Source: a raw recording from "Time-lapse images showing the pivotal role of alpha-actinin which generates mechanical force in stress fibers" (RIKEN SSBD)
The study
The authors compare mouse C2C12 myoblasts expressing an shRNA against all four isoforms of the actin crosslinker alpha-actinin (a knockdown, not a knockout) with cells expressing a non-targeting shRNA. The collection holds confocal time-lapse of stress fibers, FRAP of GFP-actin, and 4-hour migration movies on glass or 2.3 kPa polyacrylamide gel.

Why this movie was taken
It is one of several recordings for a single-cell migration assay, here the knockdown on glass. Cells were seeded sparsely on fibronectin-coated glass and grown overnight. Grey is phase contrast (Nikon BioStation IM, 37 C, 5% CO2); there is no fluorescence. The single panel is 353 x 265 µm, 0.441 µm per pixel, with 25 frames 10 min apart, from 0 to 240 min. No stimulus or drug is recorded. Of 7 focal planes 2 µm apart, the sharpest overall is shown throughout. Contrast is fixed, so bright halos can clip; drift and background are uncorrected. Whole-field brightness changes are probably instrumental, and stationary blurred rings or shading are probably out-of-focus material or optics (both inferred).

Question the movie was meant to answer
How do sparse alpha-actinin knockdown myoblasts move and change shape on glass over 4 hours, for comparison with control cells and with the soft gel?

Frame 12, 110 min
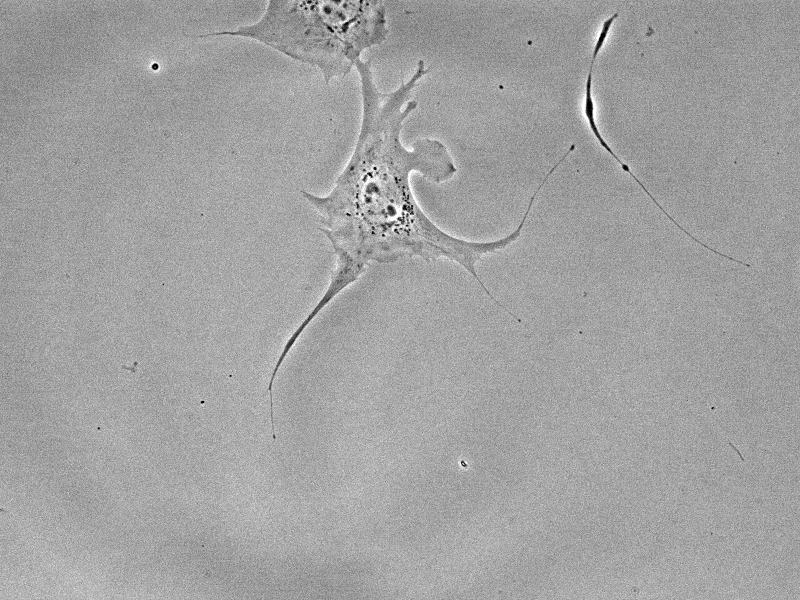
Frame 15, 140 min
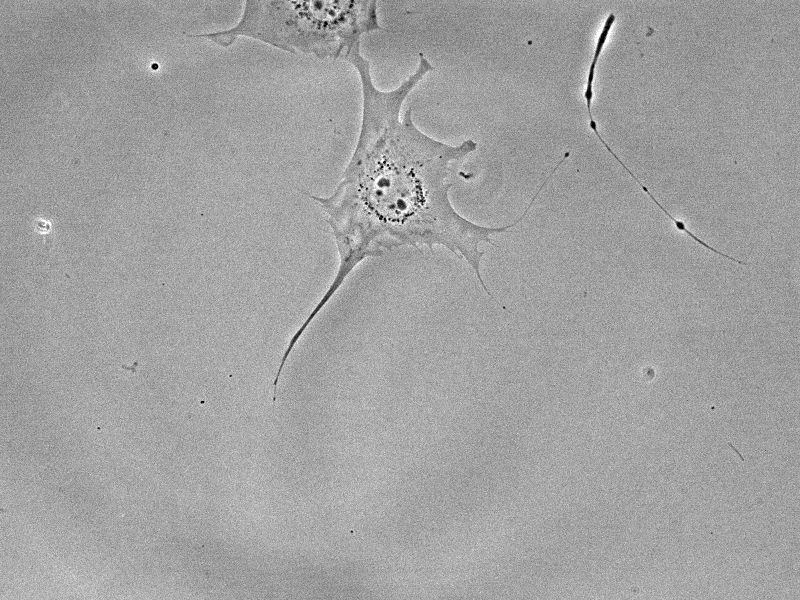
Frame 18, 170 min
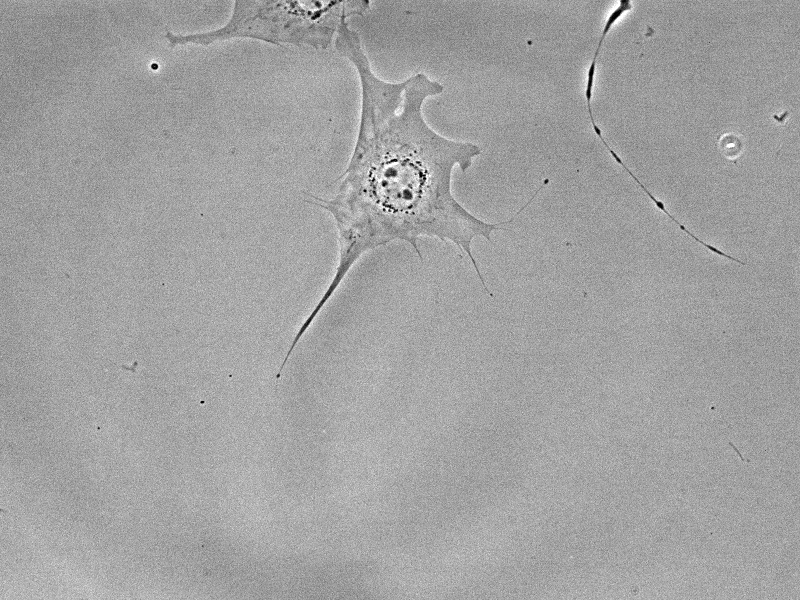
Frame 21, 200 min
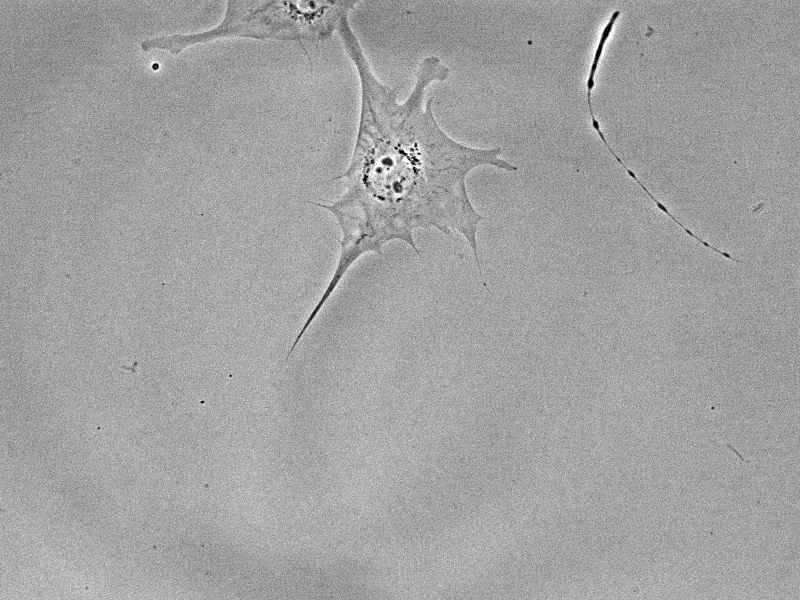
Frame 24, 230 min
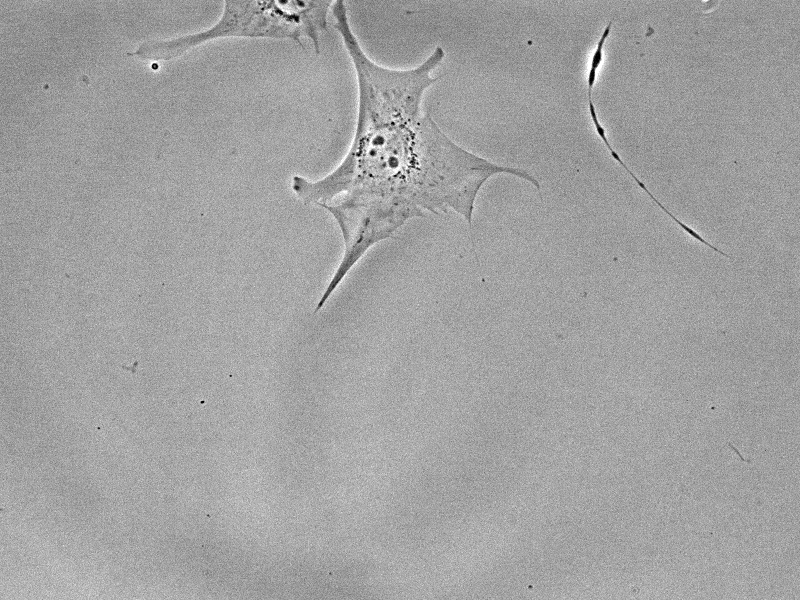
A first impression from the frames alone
A body with no visible nucleus stays motile for at least 140 min after separation. In the frames, the three-armed body loses its last visible link by about 100 min. It then extends and retracts an upper fan and redistributes dense material until 240 min. At no time does it show a nucleus with nucleoli like those of the two myoblasts. From other work, cytoplasts can protrude and migrate without a nucleus. I infer a shed myoblast fragment. If so, a migrating cell can lose a sizeable active piece, which a nucleus-tracking assay would not count.

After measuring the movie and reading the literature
Cell piece without visible nucleus stays active
In one movie, a thin body with no visible nucleus loses its last thread to a neighbouring muscle-precursor cell and keeps changing shape for the remaining 140 minutes, though it barely travels; shed cell pieces of this kind have been described before.

The decisive tests cannot be run: there is no DNA, membrane or viability dye, and filming begins after the body exists. What follows concerns one body in one movie.

Until 90 min a thin thread runs from a knockdown myoblast's right arm into the body. At 100 min it is interrupted, and the stump, ending in a bead, retracts towards the myoblast. Choice of focal plane could hide a thread in one frame, but not this steady retreat. The body is at most about 5 µm wide, and about 3 µm after separation; the neighbour's nucleus with its granule ring is roughly 25 µm. No fixed bulge suggests a hidden nucleus, although clipped black pixels and the lack of a DNA dye mean a compacted one is not excluded.

The body is not inert. Its image changes about three times as much between frames as debris or blank glass. After the break its upper tip extends beyond its earlier reach, by at least 8 µm, then withdraws about 11 µm. Against "motile": the lower end only shortens, the centroid moves about 6 µm in 140 min, the upper tip ends no farther out than it began, and the reported fan is a slight widening. "Protrusive" is the safer word. Some of the bead movement may be passive pearling.

A sister knockdown movie gives a filmed origin for similar pieces. In KD_11 one cell rounds up and divides, and between 90 and 110 min three arms are cut off. All three pieces later change shape. Two remain separate to 240 min; the third first touches a neighbour, then meets a daughter and appears to merge with it. The other four movies opened show no clear active piece. Their detached remnants are mostly static, or round up, including in control NT_1. Persistent activity is therefore not a general rule, and whether alpha-actinin loss matters is untested.

The kind of object is known. Blebbisomes are nucleus-free pieces left by retraction, joined by a membrane tube until it breaks, and motile afterwards, including from mouse fibroblasts (PMC11906356). The present body is longer, thread-like and not obviously blebbing; that and the cell type are all that is left as new. The probable source paper (PMC9958379) could not be opened.

Conclusion: separation and later shape change are real; the shed-fragment reading is probable (about 75%); cause and mechanism are untested. That a nucleus-tracking assay would miss such pieces is a reasonable inference. The useful follow-up is a blinded count of pieces shed per division in control and knockdown cells, with a DNA dye.

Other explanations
1. Slender or shrunken whole cell with a compressed nucleus, touching its neighbour: about 10%. For: no DNA stain, clipped interior, origin not filmed. Against: at most about 5 µm wide, no fixed bulge.
2. Passive pearling or contraction of a dying remnant as the whole account: about 15%. For: beading, slow lower-thread retraction, small net displacement, and remnants in NT_1 that collapse. Against: after separation the upper tip reaches beyond its earlier furthest position (y about 18-23 at 80-100 min, 6 at 130, 0 at 170), and the body does not round up in 140 min. Viability not tested.
3. Focus, drift or display artefact: under 1% for the break and the shape change. Fixed debris nearby does not change.
4. Caused by alpha-actinin loss: cannot tell. Active pieces in 2 of 4 knockdown movies and 0 of 2 controls, with only one division producing them on film; too few to compare.

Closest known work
Nearest: PMC11906356 (passages opened), blebbisomes, nucleus-free pieces up to 20 µm, from normal and cancer cells including mouse embryonic fibroblasts. Same: a retraction leaves an attached piece joined by a membrane nanotube, release comes when the tube is cut, and the piece is motile on its own. Differs: those are compact and continuously blebbing; this is a thread-like body with little net travel. Left as new: only the cell type (C2C12) and the long shape, in one body.
PMC7614879 (passages opened): actomyosin contractility severs retraction fibres in mitotic Ras-V12 cells. Similar to the severing in KD_11; the passages read do not follow severed pieces.
PMC7619237 (passages opened): some cells keep interphase shape through mitosis; shed pieces not found in the passages read.
PMC10723291 (passages opened): Rac loss makes a C. elegans leader cell fragment, and the nucleus-free patch stays functional for a time; different system.
PMC7500557, PMC12341899 and PMC4552846 (abstracts only): enucleated cells, or cut nucleus-free fragments that bleb.

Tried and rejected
Drift, repeated frames, debris motion and blank-glass noise were tested and do not explain it. Excerpting: the sharpest of 7 planes is shown, so a faint thread could drop out of focus in one frame, but the stump and its bead move steadily away over later frames, so the break stands. The 10-min interval hides the exact break time, and individual beads were not tracked between frames, so splitting or joining is inferred. Fixed contrast clips the halo and the darkest parts, which limits the nucleus test. There is no projection or averaging. A first segmentation mixed parent thread and body, so its areas and centroids were dropped. Knockdown-versus-control counting was rejected: two controls, unequal divisions, objects cut by the frame edge. True migration was rejected. The last search, on enucleated-cell motility, did not run, so older cytoplast literature is under-covered. No tool calls remained for further tests.

